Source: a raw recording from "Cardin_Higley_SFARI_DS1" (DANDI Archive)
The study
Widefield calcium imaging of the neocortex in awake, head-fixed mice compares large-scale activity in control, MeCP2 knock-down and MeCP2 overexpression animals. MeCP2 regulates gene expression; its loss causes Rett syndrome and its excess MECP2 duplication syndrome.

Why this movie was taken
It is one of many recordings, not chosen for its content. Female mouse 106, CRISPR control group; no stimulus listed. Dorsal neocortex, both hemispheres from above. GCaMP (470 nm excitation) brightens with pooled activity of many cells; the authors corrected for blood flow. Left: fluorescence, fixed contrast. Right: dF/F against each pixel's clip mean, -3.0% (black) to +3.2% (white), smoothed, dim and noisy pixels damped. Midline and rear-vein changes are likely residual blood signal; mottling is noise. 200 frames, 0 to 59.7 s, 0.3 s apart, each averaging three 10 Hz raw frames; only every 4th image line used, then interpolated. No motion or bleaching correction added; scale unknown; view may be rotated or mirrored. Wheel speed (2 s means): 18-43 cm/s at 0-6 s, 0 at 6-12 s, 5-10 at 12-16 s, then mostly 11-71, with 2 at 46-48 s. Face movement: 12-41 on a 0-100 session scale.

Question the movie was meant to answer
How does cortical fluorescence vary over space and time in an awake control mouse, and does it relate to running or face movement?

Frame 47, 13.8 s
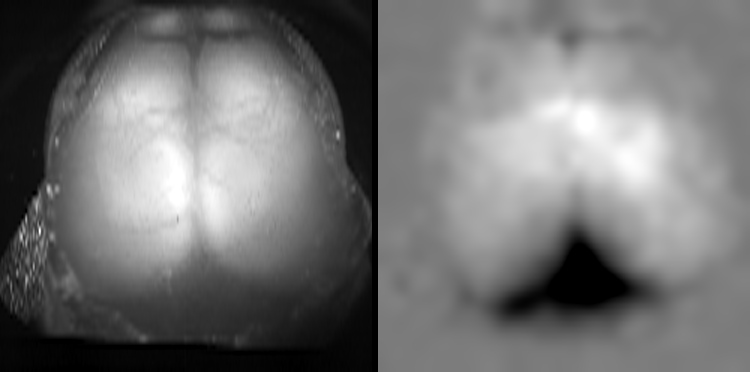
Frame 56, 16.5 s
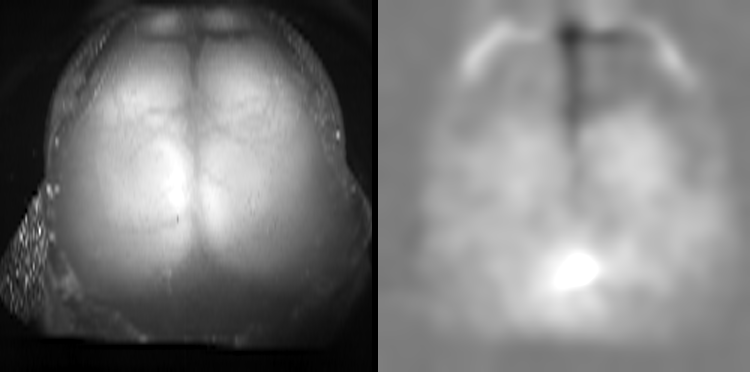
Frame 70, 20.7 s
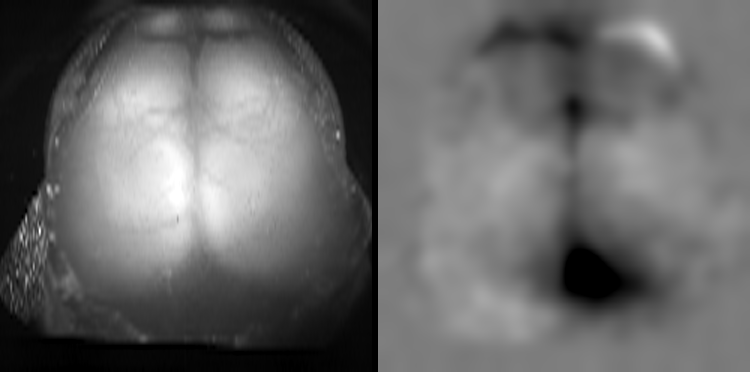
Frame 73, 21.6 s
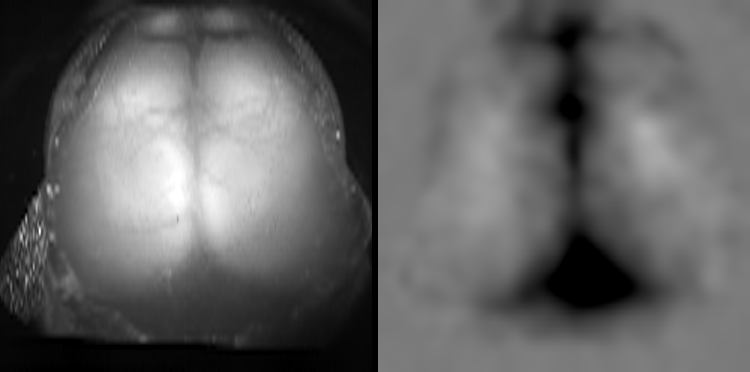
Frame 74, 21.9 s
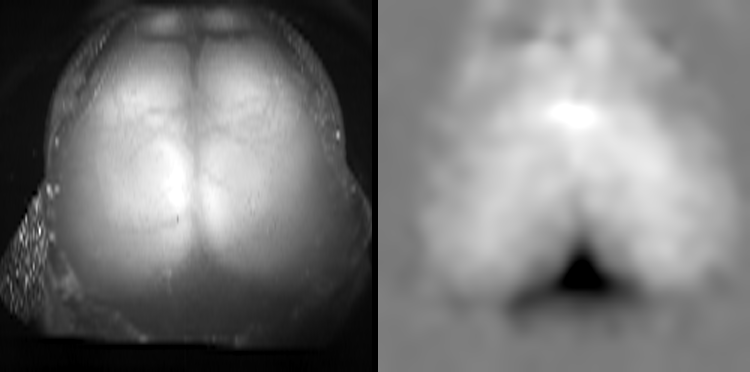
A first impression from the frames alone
Central cortical bursts arrive together with a front-only reversal of the sagittal sinus, while the rear confluence stays dark. The frames show the same combination at 13.8, 21.9, 38.7 and 48.0 s. Central cortex brightens on both sides within one or two 0.3 s steps, the anterior midline loses its deficit or turns positive, and the rear confluence remains negative. The 32.1 to 32.4 s rise looks similar, although its anterior midline was not clearly dark beforehand. The rise at 16.2 to 16.8 s differs: the confluence is bright while the anterior midline is still dark. Activity-driven blood flow usually takes about a second, so a one-step venous change is not easily explained as its consequence. By inference, one motor event such as a step or trunk contraction may drive limb sensorimotor firing and mechanically shift blood or tissue at the front. Alternatively, the cortical burst is partly the same mechanical or blood artefact, or light from active medial cortex spreads over the sinus. Which of these holds decides how far the bursts can be trusted as neuronal.

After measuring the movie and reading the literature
Front midline vein clears before rear, one clip
In one minute of one mouse, 5 of the 6 strongest bursts in central cortex came with an abrupt brightening of the front midline vein, while the rear vein junction followed about half a second later; this delay was not consistent in three other movies, and running-linked loss of blood from head veins, which is already known, probably explains most of the vein change.

Tests that the cause needs, reflectance, GFP, sub-second wheel speed and vertical motion, cannot be run here. What follows is timing and space, with mechanism inferred.

The pattern is real in this clip. At 5 of 6 strong central bursts the front midline flips from below to above its mean while the rear confluence is still below; lower thresholds give 7 of 11-12, and no circular shift matched it. The five are the reader's four plus 32.1 s. The sixth, 16.5 s, is reversed; among smaller bursts, both ends flip together at 52.5 s. 'Front-only' is too strong: the rear begins to rise in the same step at 4 of 5 and reaches half-rise 0.46-0.85 s after the front. This measure ignores the clip-mean zero and holds for different region sizes and offsets. Frame averaging and line skipping treat both ends alike and cannot create that delay.

It does not generalise. Counts elsewhere are 2 of 9 in the same mouse, 1 of 5 and 0 of 8, though abrupt restarts of running are scarce in the first two. The looser part, a front rise with a cortical burst, appears in 6 of 7, 5 of 5 and 9 of 11.

The sinus signal follows running, r 0.83 front and 0.87 rear. It is a narrow peak much larger than adjacent cortex, so spread of cortical light is rejected; in-plane motion is at most 0.05 px at the front. Published veins lose blood early in running (PMC11931294, nearest paper; PMC4181491), which gives a known explanation for a fast venous change. The reader's trunk-contraction idea is untested.

The cortical bursts are partly trustworthy. They have separate bilateral peaks, and at 25.2-25.5 s the front rises 8.6% while cortex 60 px lateral changes under 1%. Two of 12 front rises lack any cortical rise. Against this, sinus traces explain 40% of cortical variance; 31-61% of the rise survives regression at the five events, but three smaller bursts vanish. GFP-only mice rise about 1% at running onset. A blood share is therefore not excluded.

Also against the simplest story: only 48.0 s is a clear restart on the 2 s wheel data, the most anterior sinus point barely changes at 39.0 s, and no constant delay appears in cross-correlation. No source paper was found.

Verdict: a real event pattern, most likely a known running-linked venous response beside a probable neuronal burst. What is left as new, front before rear, rests on five events in one clip.

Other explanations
1. Cortical rise mainly residual blood signal (about 20%). For: shared timing, three small bursts vanish on regression, GFP-only mice rise about 1% at running onset (PMC12119086). Against: separate bilateral foci of up to 4.9%, and the 25.2 s control. Not excluded.
2. Vertical motion or focus at the front (about 8%). For: bright and dark arcs at the front rim. Against: in-plane shift at most 0.05 px there. Untested directly.
3. Cortical light spreading over the sinus (<3%): sinus change is larger and narrow.
4. Sinus glow as sole source of bursts (<5%): 25.2 s control; it does contaminate medial cortex within about 30 px.
5. Ordinary activity-driven flow causing the sinus change (<5%): same-step timing and opposite expected sign (inference).
6. For the rear delay: wheel-bout structure in one clip, different optical depth, or imperfect blood correction at the dim confluence. None excluded; the reversal at 16.5 s and lack of repeat favour a non-fixed cause.

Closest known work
Nearest: PMC11931294 (Eyre 2025; opened in part). Running causes an early haemoglobin decrease in draining veins of the sagittal sinus and in meningeal veins, before the cortical increase. Same: trigger and sign. Differs: intrinsic imaging in one small window, no front-rear comparison, no calcium. Left as new: only the unequal timing of the two sinus ends, 5 of 6 bursts in one clip.
PMC4181491 (Gao & Drew abstract; opened): 29 dural vessels constricted in running (peak -11.2%), 8 did not respond and 3 dilated. Two-photon over somatosensory cortex, not the sinus.
PMC12119086 (2025; opened in part): GFP-only fluorescence rises about 1% at running onset and the authors suspect a sagittal sinus contribution in ACC. No front-rear order.
PMC7713412 (abstract in search only, not opened): blood flow surges in regional order 0.8-1.6 s after peak running speed in rats.
Searches 12, 18, 29, 32 found no front-before-rear sinus report; open literature only.

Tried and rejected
Right-panel sinus traces: saturated, replaced by left panel. In-plane motion by region with synthetic shifts: too small (first registration call failed on a software version). Cortical light spread: rejected by profiles. Constant rear delay: not supported, change cross-correlation peaks at lag 0 (0.51; +1 and +2 frames 0.11), though event-wise half-rise lags are positive. 'Rear unchanged': rejected, its mean rise at bursts exceeds all shifts. My earlier 7 of 10 and 9-event counts used partly hand-picked thresholds and are replaced by a check.
Could processing make it? Averaging three frames to 0.3 s and keeping every 4th line blur order and edges but treat front and rear alike, so they cannot produce a 0.46-0.85 s lag. Subtracting the clip mean sets which side of zero a region is on; the lag test does not use that zero and holds for three region sizes and two offsets. Choice of this one minute, 8-bit display, and the authors' blood correction (which may leave or reverse residue) could shape amplitude, sign and how often it appears. Sinus sign is therefore inferred.

